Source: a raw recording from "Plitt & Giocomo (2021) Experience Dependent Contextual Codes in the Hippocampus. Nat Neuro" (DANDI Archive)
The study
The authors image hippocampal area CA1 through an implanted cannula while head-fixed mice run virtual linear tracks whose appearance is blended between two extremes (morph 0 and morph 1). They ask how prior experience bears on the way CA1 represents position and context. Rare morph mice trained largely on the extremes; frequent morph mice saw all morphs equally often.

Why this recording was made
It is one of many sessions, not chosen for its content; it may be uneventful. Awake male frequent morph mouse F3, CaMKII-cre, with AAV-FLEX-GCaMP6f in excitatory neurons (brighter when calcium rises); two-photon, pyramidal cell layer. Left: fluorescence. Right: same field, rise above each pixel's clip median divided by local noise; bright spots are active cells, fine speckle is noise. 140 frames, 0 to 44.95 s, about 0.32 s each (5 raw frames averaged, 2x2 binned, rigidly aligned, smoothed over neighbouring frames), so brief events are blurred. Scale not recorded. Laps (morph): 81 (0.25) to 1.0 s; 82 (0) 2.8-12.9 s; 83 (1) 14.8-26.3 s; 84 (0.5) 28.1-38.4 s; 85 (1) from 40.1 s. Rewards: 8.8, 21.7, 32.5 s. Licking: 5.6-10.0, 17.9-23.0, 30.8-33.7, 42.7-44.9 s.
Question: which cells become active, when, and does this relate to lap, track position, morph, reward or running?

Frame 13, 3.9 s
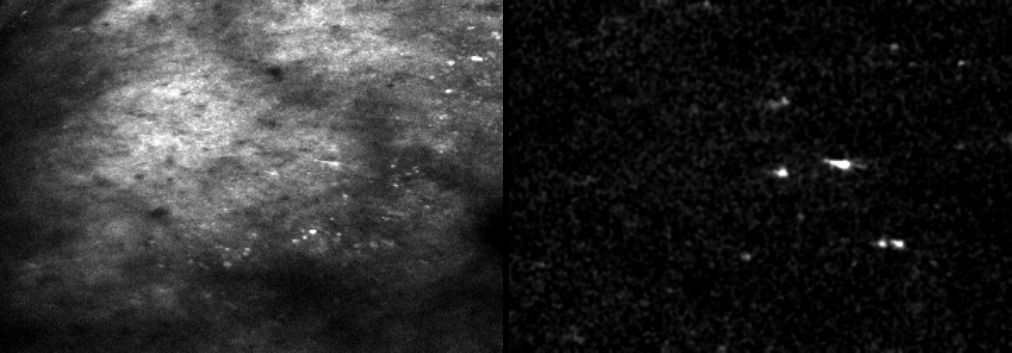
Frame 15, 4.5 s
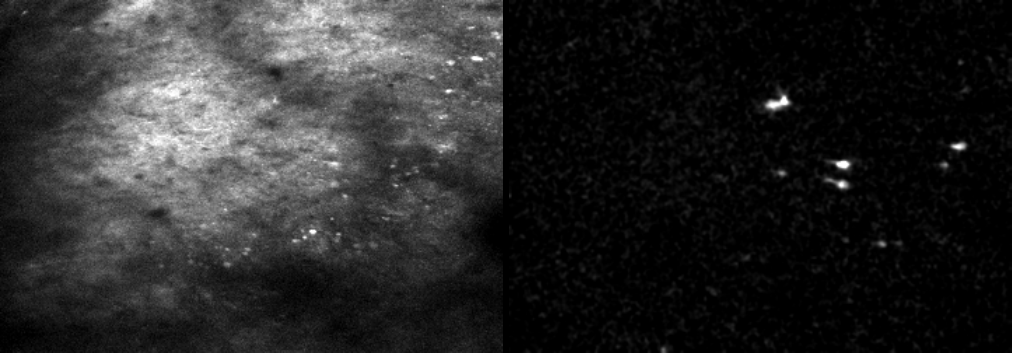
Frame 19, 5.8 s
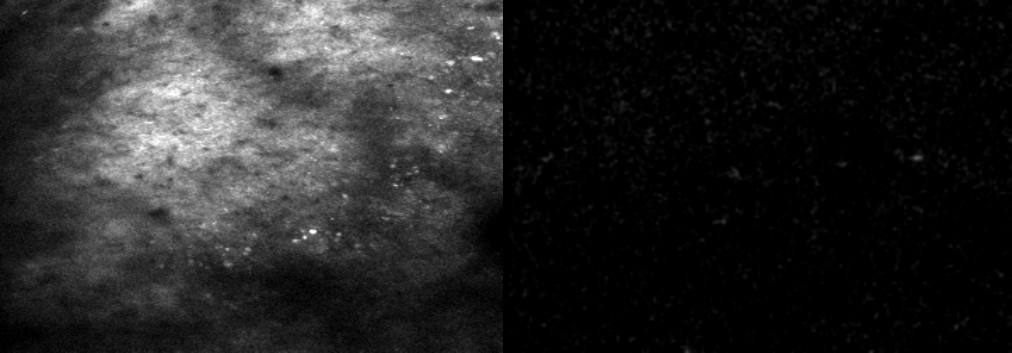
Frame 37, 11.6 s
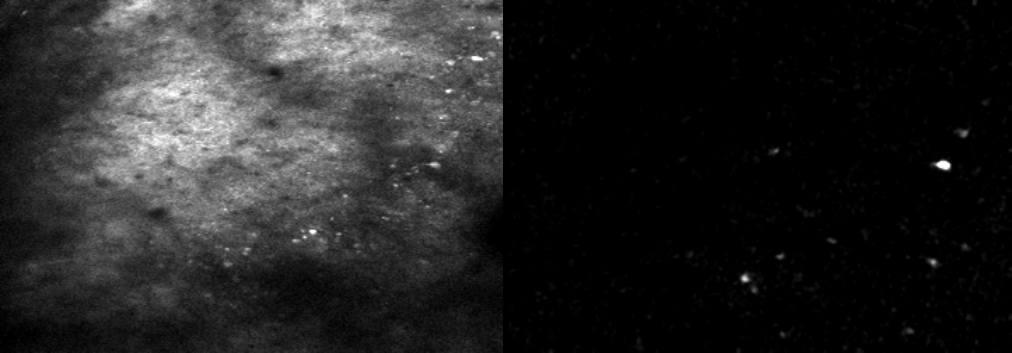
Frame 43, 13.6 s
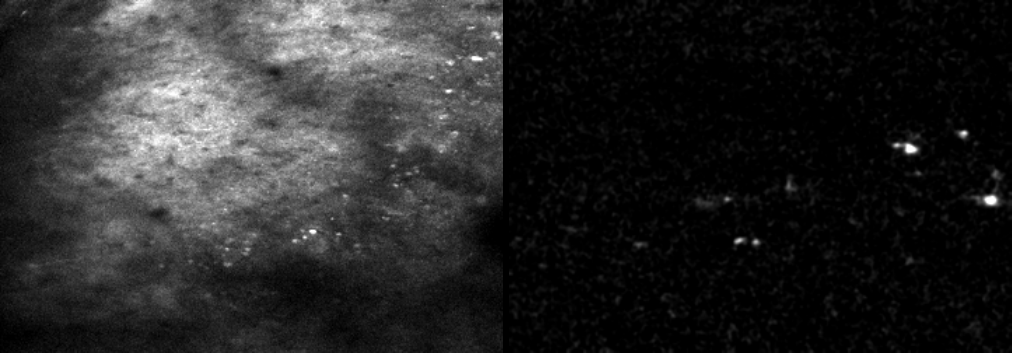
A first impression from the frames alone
One soma appears to fire at different track places at opposite morphs (about 70 cm at morph 0, about 215 cm at morph 1). Seen: the left pair member peaks at about 3.9 s (lap 82, morph 0). By eye, a strong soma occupies the same place in the close-up at 18.1-19.1 s (lap 83, morph 1), about 145 cm farther along. The notes treated these as separate cells and called the early-lap groups largely different. Known: place cells can shift fields between contexts. Inference: this may be field-shift remapping rather than on/off remapping, but irregular firing or two overlapping cells would look the same, and each morph contributes one event here.

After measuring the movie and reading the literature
One neuron, two places, but no repeat
One mouse hippocampal neuron lit up once near the start of one virtual track and once near the middle of another, but it stayed silent when the second track was run again, so the change of place cannot be put down to which track was shown.

The test that would decide this, the cell's activity on every lap of the session sorted by morph, cannot be run on a 45 s excerpt. The one further pass of morph 1 that the clip contains came out against the claim.

What the first reader saw is there. One soma of 111 detected sites, the left of a close pair, brightens on lap 82 (morph 0) at 4.2 s near 84 cm, and about three times more strongly on lap 83 (morph 1) at 18.8 s near 226 cm. Its neighbours have different time courses. Averaging and smoothing blur the timing but could not create either event.

Whether it is one cell is inferred, at about 80%. The two centroids differ by half a binned pixel, four times what photon noise predicts, and the unshifted footprints match less well than simulated copies. On the other side, the right-hand neighbour shifts by the same amount in the same direction, and a 0.7 px shift brings the match into the simulated range. Local registration accounts for only part of the shift. Elsewhere in these movies two sites proved to be mixtures, so overlap remains a real rival.

The proposed link to morph is not supported. On lap 85, again morph 1, the mouse passes 226 cm and the cell is silent, with z between -0.8 and 1.3. The measure can see such responses: other cells are active near the same place on laps 83 and 85. Four other sites, three here and one in another session of this mouse, show events at well-separated places without any change of morph, with similar footprints each time.

Some measurements go the other way. In this clip, lap-83 events recur at the same place on lap 85 in 5 of 19 cases, but on lap 82, the opposite morph, in 0 of 30. The population therefore looks context-dependent, although 5 of 19 is only modestly above the 0.15 expected at random places and the other session gives 0 of 21 and 0 of 34 between two laps of one morph. Because recurrence is so low, one silent lap weakens a field near 226 cm without excluding it. I put morph-linked relocation at 15%.

Licking is unlikely: three other lick onsets have no response.

The source paper could not be opened. The nearest paper opened, PMC13092332, reports that CA1 field positions are essentially unrelated between two virtual tracks, and PMC12483510 reports large solitary transients that form no field. Nothing is left as new beyond one example. I treat this as ordinary sparse CA1 firing and score it low.

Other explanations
1. Morph-linked field relocation, about 15%. For: two places at opposite morphs, probably one cell; no lap-83 event recurs at the same place in lap 82 (0/30). Against: 0 of 1 further morph-1 passes shows the second event; displaced events also occur without a morph change.
2. Two overlapping cells, about 20%. For: 0.70 px offset, four times photon-noise scatter; unshifted footprint correlation below simulation; local registration explains only about 0.17 px; several other repeat sites move less. Against: the neighbour has the same offset, and alignment restores 0.978.
3. Licking drives the second event, about 4%. For: it follows lick onset at 17.9 s. Against: z at most 1.4 in the 1.5 s after the other three onsets.
4. Motion, neuropil or bleed-through, about 1%. Against: compact soma, ring-corrected trace, no whole-region shift, neighbours with different time courses.

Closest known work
- PMC13092332 (passages opened), nearest. CA1 two-photon imaging in virtual tracks: for cells with a single field in both environments, field locations were essentially uncorrelated in CA1 (r = 0.08). Same: a CA1 cell at different places in two virtual contexts. Differs: lap-averaged fields, familiar versus novel tracks.
- PMC12483510 (passages opened). CA1 imaging in virtual corridors: large solitary transients frequently occur without making a place field. Same: a large one-lap event. Differs: about field formation, not morphs.
- PMC9065029 (passages opened). CA1 imaging in a geometric morph paradigm, with heterogeneous single-cell tuning changes. Differs: freely moving mice, across days.
- PMC10706252 (abstract passage only). Fields in an unchanged rewarded virtual track may relocate, vanish or stay stable across blocks. Differs: blocks, not successive laps.
Left as new: nothing beyond one more example.

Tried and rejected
- Same-field check with the other F3 movie: the field differs visibly.
- Landmark centroids as a local-motion test: too noisy, and contaminated by the active cell.
- F2 movie as a control: 856 candidate sites, too many to trust as cells. For the record, its same-morph recurrence (laps 8 and 9) was 22/154 and 21/137, against 10/117 and 7/137 between laps 7 and 9.
- Some two-event sites counted at first as one source are not: (449,195) and (280,212) have footprint correlations of 0.08 and 0.20, so they mix sources and are not used. Overlap of sources is therefore real in these data.
- Lick-driven firing: nothing at the other three onsets.

